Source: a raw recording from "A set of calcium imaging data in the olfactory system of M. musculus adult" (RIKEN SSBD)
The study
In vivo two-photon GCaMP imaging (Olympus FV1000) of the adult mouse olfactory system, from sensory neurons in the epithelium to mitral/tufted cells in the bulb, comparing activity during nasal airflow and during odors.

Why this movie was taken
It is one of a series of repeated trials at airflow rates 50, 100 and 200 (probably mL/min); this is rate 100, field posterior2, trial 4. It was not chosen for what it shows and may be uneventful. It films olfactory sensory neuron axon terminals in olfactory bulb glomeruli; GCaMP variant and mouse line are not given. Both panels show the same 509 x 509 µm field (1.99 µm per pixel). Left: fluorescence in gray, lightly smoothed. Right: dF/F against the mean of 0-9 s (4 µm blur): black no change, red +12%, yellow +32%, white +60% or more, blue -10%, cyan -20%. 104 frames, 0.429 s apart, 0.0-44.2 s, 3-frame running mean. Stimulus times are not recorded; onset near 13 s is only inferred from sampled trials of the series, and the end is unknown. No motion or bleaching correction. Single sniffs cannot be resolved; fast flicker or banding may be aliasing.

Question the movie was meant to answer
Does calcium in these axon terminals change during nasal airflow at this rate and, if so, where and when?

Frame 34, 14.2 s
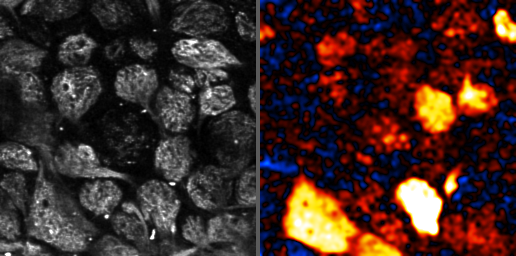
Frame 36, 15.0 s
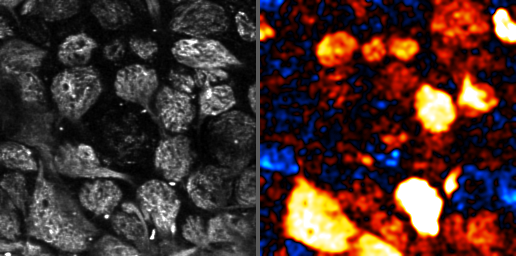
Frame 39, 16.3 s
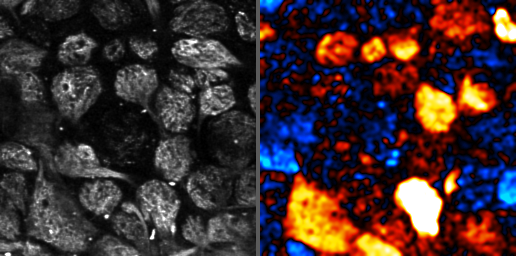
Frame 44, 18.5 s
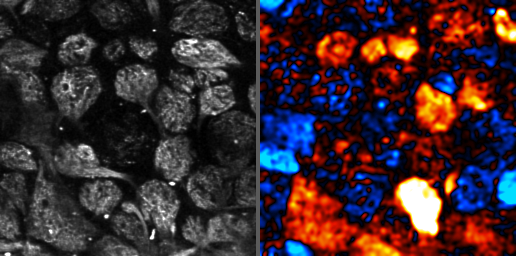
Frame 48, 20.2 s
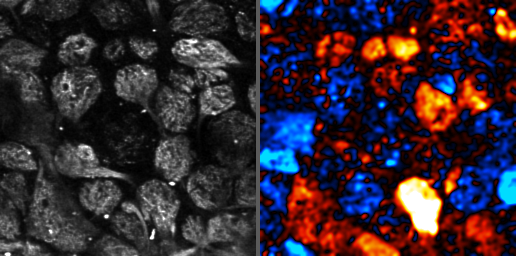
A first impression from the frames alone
Sensory axon terminals swing from calcium loss during inferred airflow to a rebound lasting more than 14 s. Frames: this glomerulus falls to about -15% during the inferred flow. It recovers within about 1-2 s of the shared drop near 24 s, overshoots to about +20%, holds, and decays slowly to 3-4% by 42.9 s. Established: olfactory sensory neurons fire tonically, and GABA-B and D2 receptors can restrain calcium entry at their terminals. Inference: a classical post-inhibitory rebound should be brief, so the long plateau suggests sustained off-firing, such as ambient odor returning when the flow stops, or long-lasting relief from presynaptic inhibition. Recovery above baseline rules out bleaching as the main cause. My notes report the same swing in the sibling trials compared.

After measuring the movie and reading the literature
One smell-input site dims, then overshoots
In one cluster of smell-nerve endings in a living mouse's brain, the calcium signal fell while (by inference) air was flowing through the nose, and after the airflow apparently stopped it rose well above its starting level and took more than ten seconds to fade, in all six recordings checked, while 17 other dimming areas showed no such overshoot.

What cannot be tested comes first. There are no valve times, no trial without flow, no reference dye, no cell bodies and no second mouse. The cause of what follows is inference.

What is seen is firm but narrow. The glomerulus cut by the left edge falls to -25% during the inferred flow period of the main movie. It starts to rise within a frame or two of the shared drop at 24.0 s, crosses baseline at about 25.7 s, holds near +20% to 36 s and is at +4% from 42 s. The sequence occurs in 6 of 6 movies at three flow settings. It occurs in one glomerulus: of 17 other suppressed regions, none averages above +10% at 27-36 s in any movie.

Drift, bleaching, saturation and a field-wide focus change do not explain it. Using only every third frame, to undo the running mean, all rebound samples in all six movies stay above three baseline SDs. Some measurements argue for caution. The rebound adds a nearly even amount of light across the glomerulus instead of scaling its resting pattern, its internal contrast drops, and a dim ring below it brightens. This could mean that other axons, or the same structure out of focus, supply the rebound. In one movie the fall begins before the inferred onset, in another the rise begins before 24 s, and baselines drift in two.

My preferred account is that flow removes or opposes an ongoing drive, the neurons partly de-adapt, and its return overshoots and re-adapts. That most suppressed areas do not overshoot weakens it as a general rule, and makes a stimulus present only in still air almost as likely. Relief from GABA-B or D2 inhibition is possible but less favoured. The rebound looks smaller at higher flow, but its percentage ranks exactly inversely with resting brightness (n=6), so I make no claim about rate.

The probable source (Iwata et al. 2017) was not readable. The nearest paper opened, PMC13066794, reports rebound excitation after suppression in mitral/tufted glomerular dendrites after odors and argues that sensory inhibition alone cannot cause it. Suppression in sensory terminals is known (PMC6597857; PMC7335155). What may be new is a similar sequence in sensory terminals, with airflow, in one glomerulus: a new case of a known kind. Valve times, no-flow trials, cleaned air, a second mouse and matching cell bodies with and without GABA-B/D2 blockers would settle it.

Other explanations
1. True OFF drive: something that rises only when air is still (odor or gas accumulating, pressure change at shut-off, resumed breathing). For: fast onset, and it explains why only 1 of 18 suppressed areas overshoots, and an additive rebound if other axons of the glomerulus are recruited. Against: needs adaptation or clearance to fade by 42 s. About 28%; not separable here from the best account.

2. Presynaptic relief (GABA-B/D2). For: terminals can change without sensory firing. Against: GABA-B control is cited as largely intraglomerular (PMC7335155), this glomerulus is not excited by flow, and the other suppressed areas do not overshoot. About 17%.

3. Intrinsic post-inhibitory rebound. Against: peak 4-8 s after offset and >10 s decay are long for membrane rebound (established knowledge), though indicator and averaging blur time. About 8%.

4. Artefact (motion, local focus, blood, bleaching, display). Against: drift <=0.2 px, neighbour sharpness unchanged, 6 of 6, above baseline. For: the glomerulus is cut by the frame edge, its contrast drops, the rebound is additive and the ring below brightens, so out-of-focus light from the same or a nearby structure could contribute. About 12%.

Flow rate: the rebound percentage ranks perfectly inversely with F0 (Spearman -1.0, n=6), so division by a changing baseline explains much of the apparent fall from rate 50 to 200. Absolute peak minus F0 is .113, .130, .119, .130, .087, .092. Rate, baseline, trial order and small focus differences between movies (texture match 0.81 for 50_1, 0.84 for 200_1) are confounded; no rate claim is made.

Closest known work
Nearest: PMC13066794 (opened). Mouse mitral/tufted glomerular dendrites show persistent inverted OFF responses, including 'rebound excitation of glomeruli after suppression'. Same: sign and seconds-long duration. Differs: odor not airflow, output neurons not sensory terminals. Left as possibly new: a similar suppress-then-rebound sequence in sensory axon terminals, with airflow, in one glomerulus. The authors say sensory neuron activity largely ceases after odor offset and argue that sensory inhibition is unlikely to be the sole cause.

PMC6597857 (opened): mouse sensory terminals, inhalation-linked suppression in 3/72 glomeruli, clean-air excitation in 1/72. Same: suppression in terminals. Differs: single inhalations, no rebound in passages read.

PMC13116878 (opened): basal glomerular activity, partly driven by sensory spiking and airflow. Differs: mixed cells, no rebound in passages read.

PMC7335155 (opened): inhibitory odor responses in sensory glomeruli, less easily detected in somata; no flow-off rebound in passages read.

PMC4585128 (opened): sensory adaptation to long odor; no rebound in passages read.

PMC5676773 (opened): fly sensory inhibition; search words rebound and offset had no match.

PMC4826873, PMC3621990 (abstracts only): PI3K-dependent odor inhibition of mammalian sensory neurons.

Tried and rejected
- Lateral motion: drift <=0.2 px, correction has no effect.
- Field-wide focus shift within a movie: neighbour sharpness constant. Purely local out-of-focus light is not excluded.
- Saturation and edge: unsaturated interior gives the same swing.
- Running mean, blur, single plane: every-third-frame samples keep the effect. Blur cannot make a sign reversal in one glomerulus, but averaging limits timing to about 0.4 s. Nothing is a depth projection; the excerpt starts and ends near baseline, so the full return is not always seen (200_1 still +16% from 42 s).
- Generic overshoot after suppression: 0 of 17 other regions above +10%. Two weaker ones exceed 3 SD of their own baseline in some movies: (x12,y192) in 2 of 6 (+7%), (x98,y207) in 1 of 6 (+8%).
- Flow-rate dependence: dropped (confounded with F0, Spearman -1.0).
- 'Same texture' (r = 0.93 in the main movie) as proof that the same terminals scale up: dropped, since the rebound is nearly additive.
- Literature for a mammalian sensory-terminal flow-off rebound: none found in ten searches; not proof of absence.

